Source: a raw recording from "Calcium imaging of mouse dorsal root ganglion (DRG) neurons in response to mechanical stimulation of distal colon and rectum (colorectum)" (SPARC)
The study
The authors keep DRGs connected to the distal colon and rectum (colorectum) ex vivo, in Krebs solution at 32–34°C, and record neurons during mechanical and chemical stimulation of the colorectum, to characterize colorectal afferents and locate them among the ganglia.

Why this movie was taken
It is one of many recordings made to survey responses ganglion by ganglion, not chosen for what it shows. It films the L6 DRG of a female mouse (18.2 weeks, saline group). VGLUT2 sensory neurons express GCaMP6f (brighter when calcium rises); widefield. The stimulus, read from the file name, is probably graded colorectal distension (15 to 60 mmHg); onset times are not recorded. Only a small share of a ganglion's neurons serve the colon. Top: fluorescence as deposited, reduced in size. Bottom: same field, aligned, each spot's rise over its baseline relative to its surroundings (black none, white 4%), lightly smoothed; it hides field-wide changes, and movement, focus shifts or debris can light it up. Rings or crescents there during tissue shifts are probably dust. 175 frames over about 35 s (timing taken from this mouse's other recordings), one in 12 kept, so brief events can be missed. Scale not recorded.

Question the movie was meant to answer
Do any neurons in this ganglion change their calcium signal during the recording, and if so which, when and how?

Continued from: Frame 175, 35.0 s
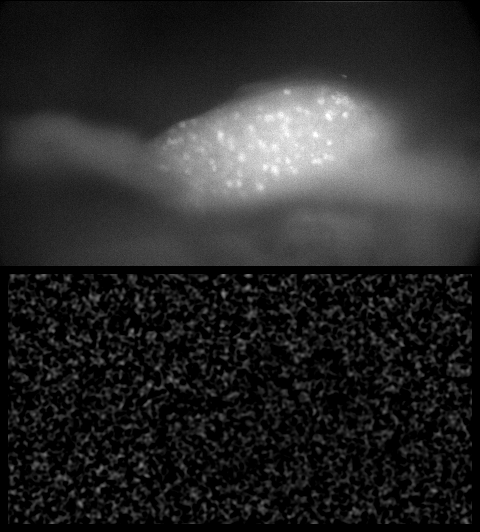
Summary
The L6 ganglion holds sensory somata whose peripheral axons can carry spikes in from organs such as the colorectum. When spikes invade a soma, calcium channels open and GCaMP6f brightens, then dims as the cell clears calcium. For the first 4.7 s the ganglion is still and quiet. It then shifts slightly four times, at about 4.8, 11.2, 17.8 and 24.3 s, for about 5 s each, which matches the 15, 30, 45 and 60 mmHg steps of 5 s used earlier in this preparation [PMC6513768]. A neuron at the upper margin fires in all four periods, reaching about 14, 19, 17 and 21% above rest, and partly clears its calcium between them. A blurred neighbour joins from the first step at 6–9% and weakens later. A point beside the bright-soma cluster joins weakly from the second. A neuron beside a bright soma starts near 20.9 s, late in the third, reaches about 12% in the fourth and is at rest by about 32 s. The marginal cell declines more slowly and fires one brief burst at 32.0 s. Most other somata stay near rest.

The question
The movie answers it for at least three neurons. Yes: the marginal neuron raised its calcium from 5.0 s in four bouts (6.2, 11.9, 18.5 and 29.2 s), falling at 10.7, 16.9, 24.1 and 31.2 s, and the neuron beside the bright soma did so from 20.9 to about 31.5 s (21.7, 24.7, 29.2 s). The marginal cell's blurred neighbour also responded (6.2 s), and the inner point probably did (12.9, 18.5, 24.7 s). The measured movement predicts at most about 3% at the marginal soma and under half a percent at the later cell, and nearby bright somata stay within 2%. Two other distension recordings of this ganglion show the same timing at the marginal site, and a fluid-flow recording shows no matching bouts at either the marginal or the later site. Distension is therefore the likely cause, though pressure was not recorded. The rise map hid much of this, because its baseline is too high for cells active most of the time.

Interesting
1. The neurons joined at different steps: the marginal cell and its neighbour at the first, the inner point at the second, the cell beside the bright soma at the third. Low-threshold afferents answer all pressures and high-threshold ones only 30 mmHg and above [PMC6513768], so both kinds may be present. Confidence is moderate; slow recruitment over repeated stretch would look similar, and in another recording the last cell's position fluctuated before distension. Steps in random order, with pressure recorded, would test it.

2. The clearly active neurons lie at one end of the ganglion. High-threshold muscular afferents cluster toward the caudal part of L6, while other classes are widespread [PMC6513768]; the orientation here is not recorded. Confidence is low with so few cells. Mapping responses in several oriented L6 ganglia, with retrograde tracing, would test it.

3. The marginal cell's blurred neighbour brightened at stimulus onset here and also in a fluid-flow recording. It may serve both muscle and mucosa, as muscular-mucosal afferents do. Confidence is low, because the cell is out of focus and could be two neurons. Refocusing on it and alternating flow with distension would test it.

